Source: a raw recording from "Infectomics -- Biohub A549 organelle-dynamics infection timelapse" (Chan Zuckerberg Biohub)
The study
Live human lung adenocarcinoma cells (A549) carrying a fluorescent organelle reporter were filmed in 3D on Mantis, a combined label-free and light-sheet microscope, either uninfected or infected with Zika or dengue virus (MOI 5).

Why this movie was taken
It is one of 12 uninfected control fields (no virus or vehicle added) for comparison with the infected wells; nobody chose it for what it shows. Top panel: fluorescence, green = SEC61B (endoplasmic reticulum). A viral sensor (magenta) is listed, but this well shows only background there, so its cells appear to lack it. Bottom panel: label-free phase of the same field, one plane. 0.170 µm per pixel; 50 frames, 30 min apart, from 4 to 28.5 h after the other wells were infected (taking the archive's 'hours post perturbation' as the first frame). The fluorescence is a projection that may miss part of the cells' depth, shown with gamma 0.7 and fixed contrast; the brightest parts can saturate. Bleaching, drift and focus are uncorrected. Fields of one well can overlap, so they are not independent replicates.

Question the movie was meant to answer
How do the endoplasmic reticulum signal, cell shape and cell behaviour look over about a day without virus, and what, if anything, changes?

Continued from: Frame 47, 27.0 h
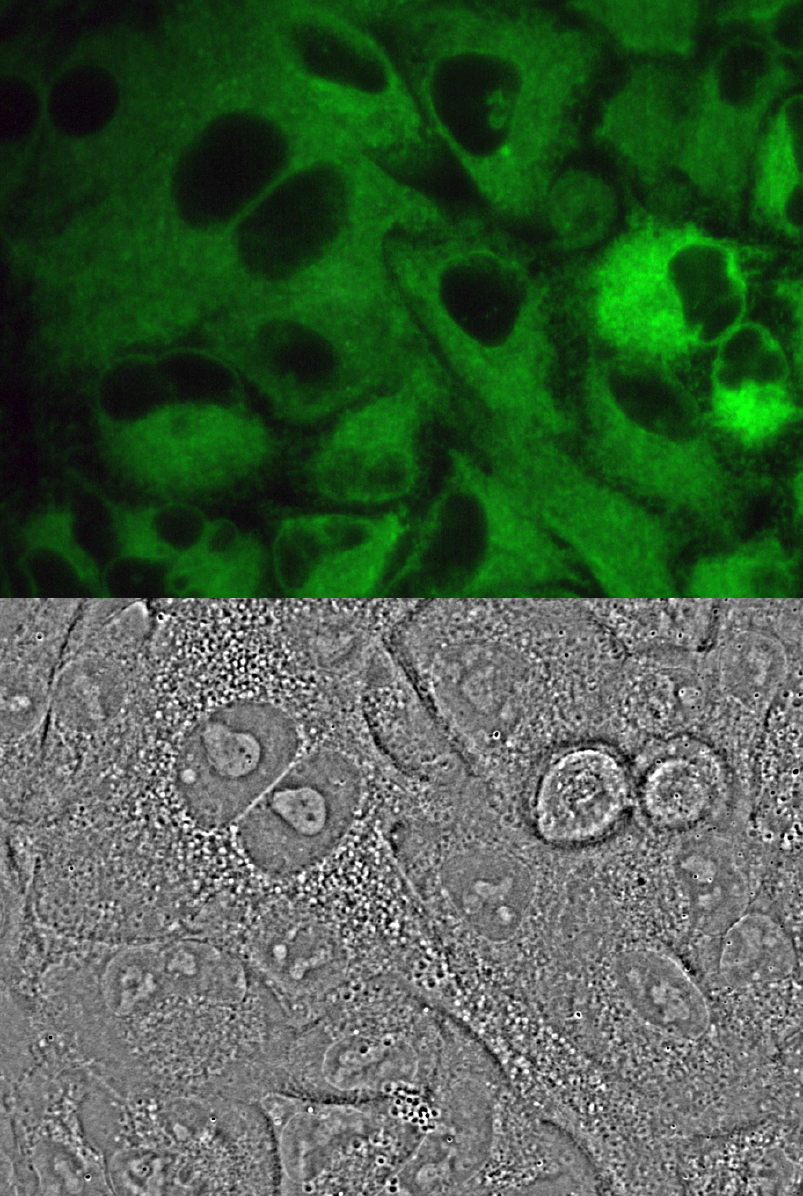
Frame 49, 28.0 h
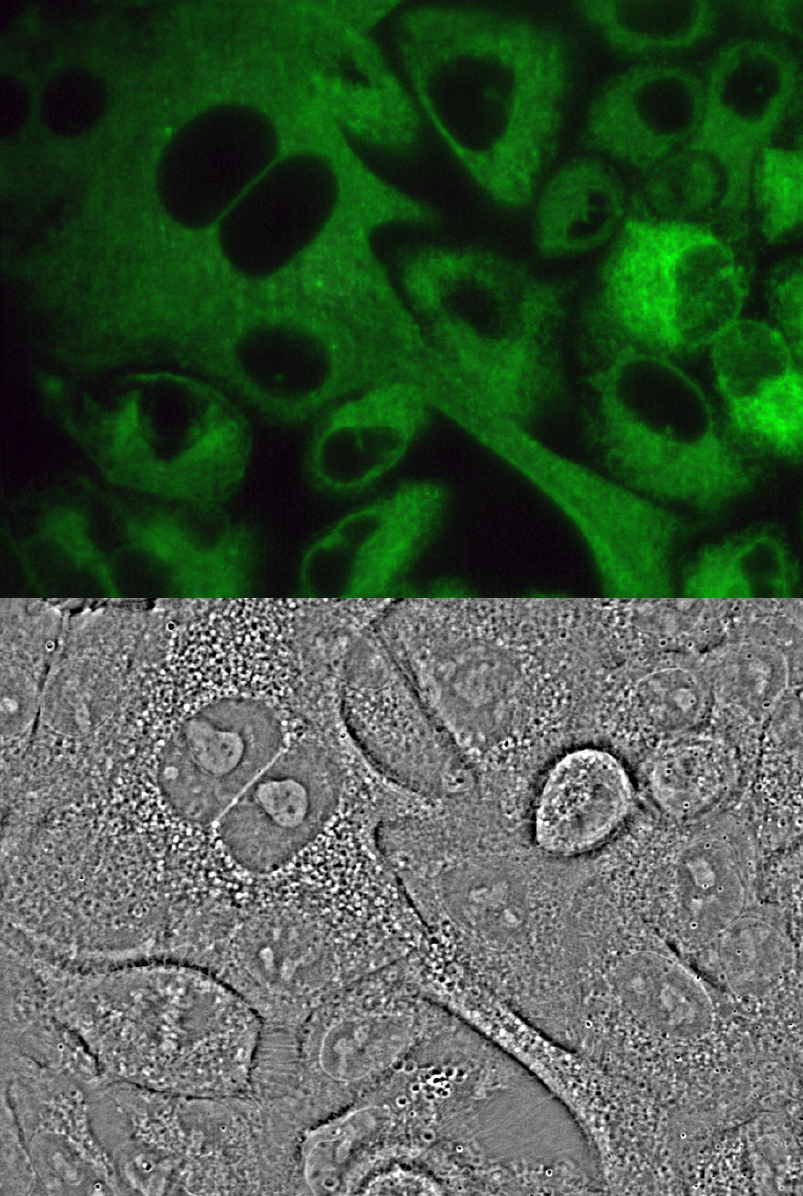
Two more cells are drawing in, and the one at the left has very probably entered mitosis, the eighth in this field. At 27 h its nucleus had two nucleolus-bearing lobes, which SEC61B shows as one elongated space by 27.5 h, favouring a single lobed nucleus over two. By 28 h the cell has thick, retracted edges with probable retraction fibres beside it, ER strands crossing an irregular central space, and a column of coarse bodies replacing its nucleoli in phase. This fits chromosomes congressing in prometaphase, though they are unlabelled.

The cell under the binucleate cell's arm thins to lacy ER by 27.5 h, then vacates striated ground by 28 h. A thick-edged round cell at the lower border is probably its rounded body, but mitosis is unproven. The exposed arm bows inward and thickens its edge, consistent with tension once its neighbour withdrew.

The seventh division's daughters respread unequally: the right one flattens, while the left stays rounded around small ER-free gaps.

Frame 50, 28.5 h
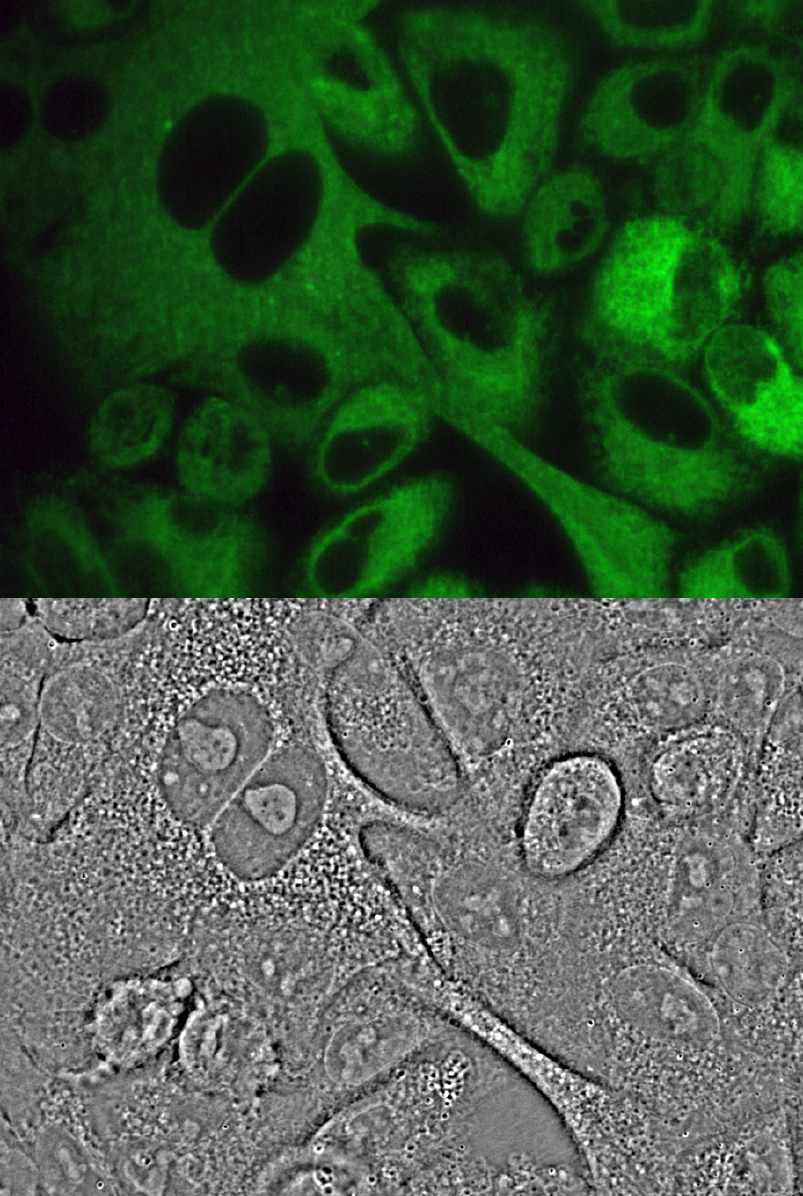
The eighth mitotic cell has divided, confirming mitosis at 28 h. Two small daughters lie side by side, across the axis of the earlier column of coarse bodies, so that column was probably chromosomes already near a metaphase plate. Their edges are blebbed, as when cortical contractility remains high after furrowing, and SEC61B membranes curl around narrow ER-free slits, consistent with ER closing on compact chromatin. At the top border, another cell has drawn its visible part into a smooth, thick-edged curve, possibly the start of rounding.

The seventh division's left daughter remains rounded 2 h after division, with irregular ER-free gaps, so its respreading is delayed. Beneath the binucleate cell's arm, the vacated ground stays mostly bare, so the withdrawn cell has not clearly respread and its mitosis remains unproven. The arm's right edge sharpens along a longer stretch and its paired nuclei shift only about 1-2 µm, consistent with continuing contraction.

Without virus, then, this field shows repeated ER remodelling at mitosis, lobed nuclei and mobile cell margins. Its SEC61B signal is dimmer than at 4 h, but bleaching, sampling depth and reporter loss cannot be told apart here.

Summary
This A549 layer kept its ER continuous while its cells repeatedly rounded, divided and respread. In interphase, SEC61B membrane filled the cytoplasm and bounded the nuclei. At mitosis, cells drew in their margins, usually within about 30 min, and ER folds or strands invaded the former nuclear space, as expected at envelope breakdown. Two daughters usually followed by the next half-hour or hour, then most flattened while ER re-enclosed nuclei and nucleolus-like bodies returned.

Eight cells divided in view: three between 4 and 9.5 h, and five between 20.5 and 28.5 h. Border cells probably divided partly out of view at about 13.5 h (lower left), 24-25 h (lower right corner) and 25.5-26 h (right); another at the right border drew in at 21.5 h. The seventh drew in over about two hours, and one of its daughters stayed rounded to the end. Many daughters had lobed nuclei, which in one rounded out only over about 6 h.

A large, probably binucleate cell never divided. Its paired nuclei moved together, toward its lower arm until 15.5 h and then mostly away from it. Refractile granules grew much denser around them, mainly between about 8 and 18 h, and the arm narrowed to a thin strand by 28.5 h.

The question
The movie answers this partly. Without virus, ER reorganised locally and mostly transiently at mitosis (9, 20.5, 22 and 28-28.5 h), while interphase cells kept nucleoli, mostly spread shapes and mobile margins. No cell visibly died, and divisions continued to the end.

Field-wide fading or blurring at 7, 12.5, 16.5-17 and 22.5 h reversed while phase outlines persisted. Two other uninfected fields of this well faded or blurred at the same times, so the cause is shared sampling depth or focus, not biology of these cells. Mean SEC61B signal at 28.5 h was about 55% of its 4 h level here and about 58% and 75% in those fields. Such a shared decline fits bleaching, though reporter loss is not excluded. Around the binucleate cell's nuclei it fell further, to about 40%, for reasons that cell height, granule crowding and real ER loss could each supply. Three fields cannot set the normal range or show what virus changes.

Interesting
1. The probable binucleate cell passed 24.5 h without dividing, its nuclei abutting and moving as a pair while granules massed around them. A two-nucleus cell in another field of the well also seems to stay undivided. Extra centrosomes after failed cytokinesis can trigger p53-dependent arrest (PMC5287111), but other work argues that such cells need not arrest (PMC554097). The granules may be lipid, which accumulates in long-term A549 cultures (PMC5085087), or other vesicles. I am fairly confident of the behaviour, not the cause. DNA, membrane and lipid dyes, a FUCCI reporter, and actomyosin or dynein inhibition would test this.

2. Daughter nuclei often stayed lobed for hours, with nucleoli already present, as after the third, fourth and fifth divisions. Incomplete chromosome gathering or ER trapped between chromatin masses could explain it. I am moderately confident, because sampling depth sometimes mimics folds. Histone and lamin reporters in full-depth stacks would separate lobes from micronuclei.

3. Both daughters of the fourth division still had bright ER massed on one side of the nucleus at 28.5 h, over 7 h after furrowing. This could reflect ER partitioning, centrosome position or simply cell thickness; I am unsure. Centrosome and cytosolic volume markers, with more divisions, would distinguish these.

